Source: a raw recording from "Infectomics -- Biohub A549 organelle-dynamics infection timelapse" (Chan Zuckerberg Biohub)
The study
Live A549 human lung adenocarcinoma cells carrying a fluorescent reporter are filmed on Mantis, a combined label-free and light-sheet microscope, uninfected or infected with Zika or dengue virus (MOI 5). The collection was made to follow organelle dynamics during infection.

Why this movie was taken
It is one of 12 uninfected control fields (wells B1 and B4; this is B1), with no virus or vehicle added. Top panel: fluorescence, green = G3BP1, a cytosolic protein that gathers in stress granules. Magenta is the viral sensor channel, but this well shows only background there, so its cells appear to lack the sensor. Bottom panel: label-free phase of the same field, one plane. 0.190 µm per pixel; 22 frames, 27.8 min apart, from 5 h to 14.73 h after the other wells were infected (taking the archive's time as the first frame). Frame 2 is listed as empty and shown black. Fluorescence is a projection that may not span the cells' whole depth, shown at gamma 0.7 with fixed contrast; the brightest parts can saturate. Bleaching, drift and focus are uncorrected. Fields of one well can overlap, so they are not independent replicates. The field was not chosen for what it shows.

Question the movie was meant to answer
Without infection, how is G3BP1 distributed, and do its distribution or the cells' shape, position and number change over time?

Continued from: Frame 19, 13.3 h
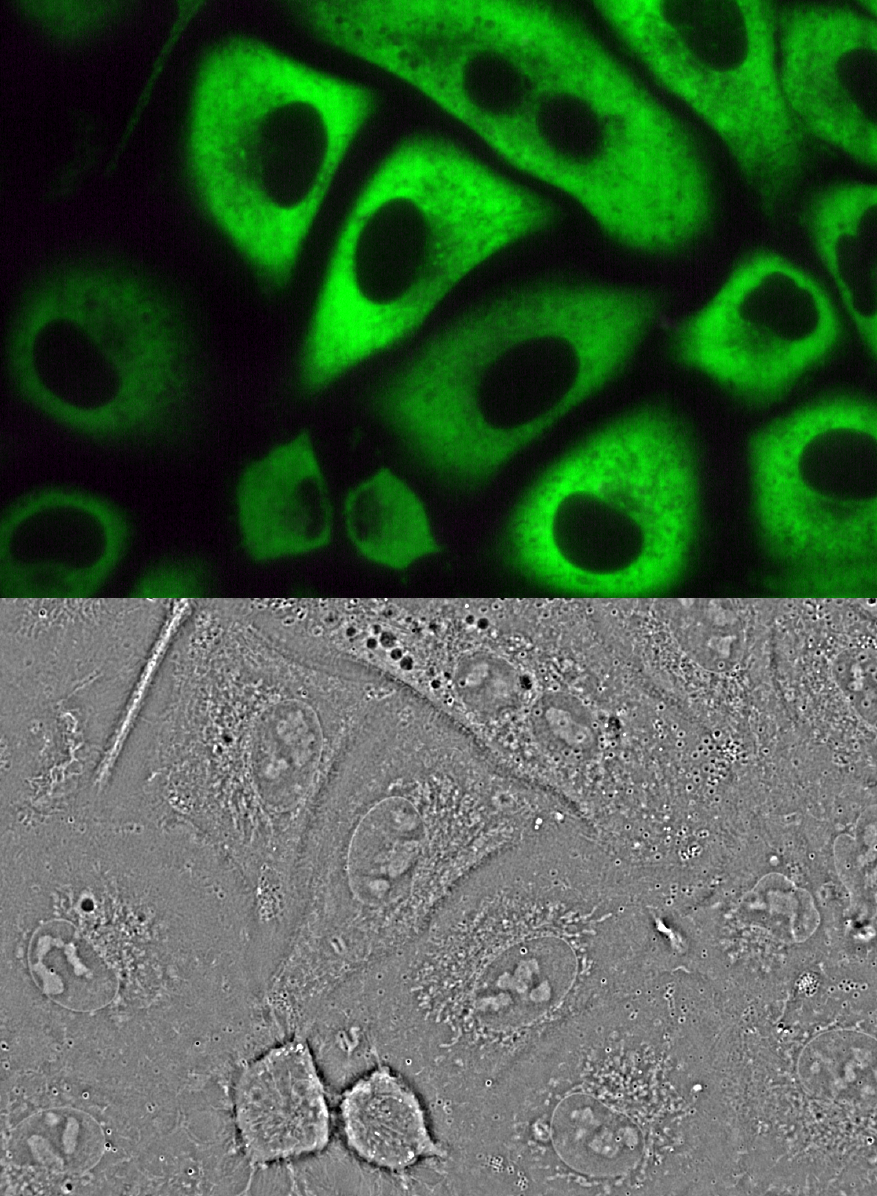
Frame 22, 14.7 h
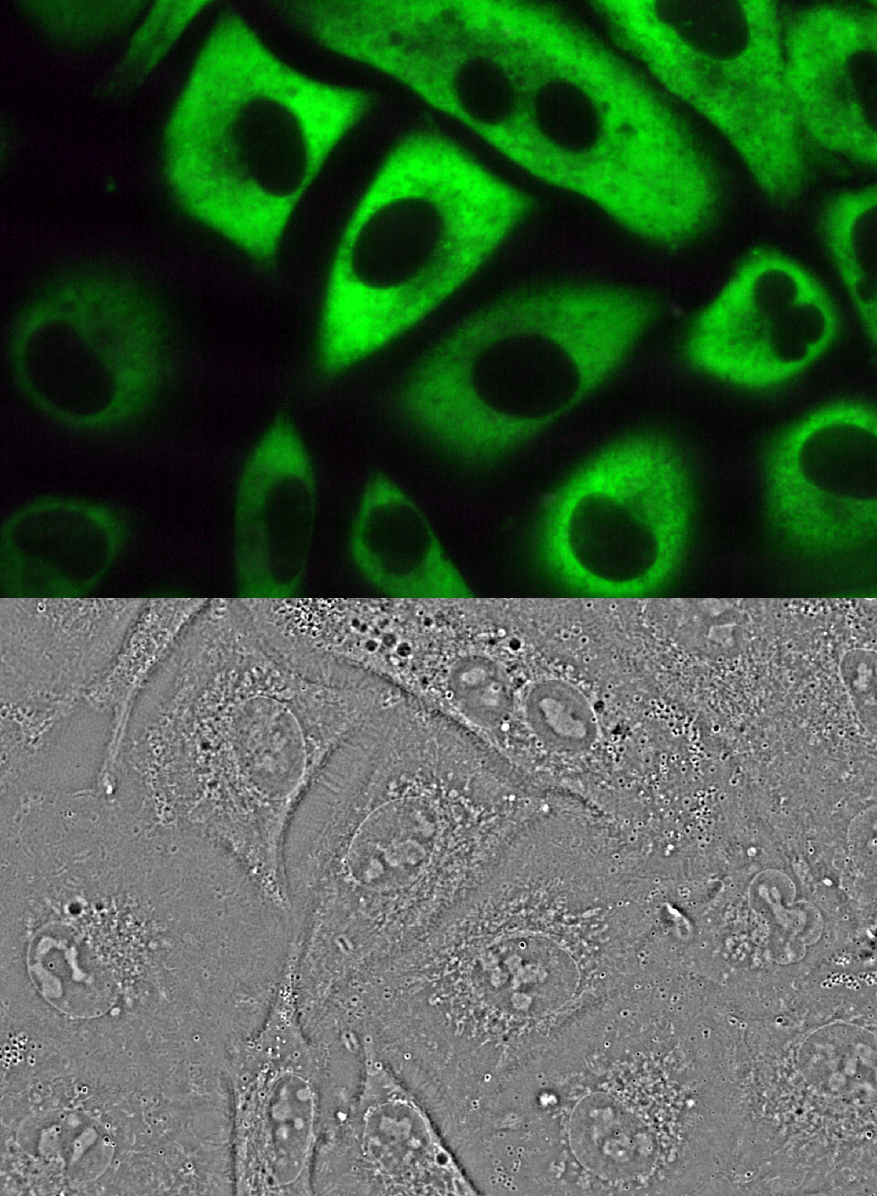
The second pair of daughters is returning to interphase while still finishing cytokinesis. Most spreading occurs by 13.8 h, when the angular cells have become long spindles and a short bar joins their facing sides, probably the midbody bridge. It persists at 14.3 h; by 14.7 h only a small refractile dot is left in the gap, probably a midbody remnant after abscission, though thin bridge ends could be out of the phase plane. Their nuclei enlarge and regain nucleoli, with G3BP1 increasingly excluded as in the first pair.

One earlier daughter's nucleus becomes more deeply lobed from 13.8 h, nearly four hours after division by the end, although its area now holds near 130 µm². Lobing that deepens does not fit slow rounding after mitosis. Uneven chromosome segregation or cytoskeletal indentation could explain it.

The arm in the opening changes in two parts: its base broadens and refills with G3BP1 from 13.8 h, while the outer stretch stays a thin, nearly empty thread ending in a small bead, probably a trailing fibre still stuck to the substrate. The edge cell's inner border has retracted, leaving fine fibres across the gap, as its outer margin advances about 3 µm further.

G3BP1 ends the movie diffuse, with sparse specks still in the edge and upper central cells: migration and two divisions produced no general granule response. Softer fluorescence at 14.7 h makes apparent shrinkage elsewhere unreliable.

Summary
These uninfected A549 cells crawl, spread and divide while G3BP1 stays dispersed through the cytosol and excluded from interphase nuclei. From other work, G3BP1 promotes condensation of mRNAs released from polysomes (PMC10824102); the diffuse reporter fits cells without such a release, though translation was not measured.

At the open border, the upper edge cell alternates between protrusion and retraction: its outer margin swings by 7–8 µm until 6.9 h, stalls while the cell elongates along its neighbour at 8.2 h, then spreads outward again by 9.6 h. By 14.7 h its inner border has also let go, and the net result is a shift of about 12 µm toward open substrate. Actin assembly and myosin contraction probably drive this. Most other interphase cells move less.

Two cells divide. The right-hand cell rounds by 10.1 h and is two daughters by 11.0 h; the lower left-central cell loses its nucleoli at 12.4 h, rounds by 12.9 h, is two by 13.3 h and keeps a midbody bridge until 14.3 h. In each, G3BP1 enters the former nuclear space, then is excluded again as envelopes re-form and the daughters flatten. The upper right cell, compact at 5.0 h and flat with a clearing, lobed nucleus by 5.9 h, had probably just come from a third, unseen division.

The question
G3BP1 is diffuse and cytoplasmic throughout (5.0, 6.9, 9.6, 12.4 and 14.7 h), apart from sparse juxtanuclear specks: persistent in the edge cell, variable in the upper central cell and weaker in the lower central cell after 11.5 h. Its only large redistribution accompanies mitosis (10.1–11.0 and 12.9–13.3 h). Cell shape and position do change, most at the free edge. Several interphase nuclei widen by roughly 20–40%, as do some in another field of this well, through cell-cycle growth or flattening. Two divisions add two cells; I saw no death, but cells crossing the field boundary make a net count unreliable.

The movie answers clearly that no general granule response was visible here. It answers only partly for subtler change: granules could form and dissolve within 28 min, one frame is empty, and bleaching and focus confound brightness. One field cannot represent all controls. In a dengue-well field imaged the same way, one cell gains many bright G3BP1 foci by 12.9 h, so such foci would be visible if they formed; their cause there is not shown.

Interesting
1. One daughter's nucleus lobes more deeply from 13.8 h, and its sister's, cut by the field edge, is lobed too; the upper right cell's young nucleus instead rounds out by 8.2 h. Their parent carried a round, G3BP1-excluding body beside the nucleus from 5.0 h, with an envelope-like rim, possibly a micronucleus. Micronuclear chromosomes often missegregate at the next division (PMC6505630), which could link them; a vacuole and cytoskeletal indentation are alternatives. The lobing is certain, the link speculative. Test with H2B and lamin markers through mitosis.

2. G3BP1 specks stay beside nuclei, in the organelle-rich zone, without becoming widespread. They could be small RNP assemblies or reporter at an organelle; other work places G3BP1 at the lysosomal surface when stress granules are absent (PMC8586448). Their presence is fairly certain, their identity unknown. Test with TIA1, poly(A) RNA and LAMP1 co-labelling; cycloheximide should dissolve stress granules, and arsenite would check the reporter.

3. The arm in the opening loses G3BP1-rich cytoplasm by 12.4–13.3 h; its base then refills from 13.8 h while its outer part stays a thin, emptied thread. Cytosol may drain from a stretched protrusion and return only where the cell re-spreads. The change is fairly certain, the cause a guess. Test with actin and volume markers, plus myosin II or Arp2/3 inhibition.

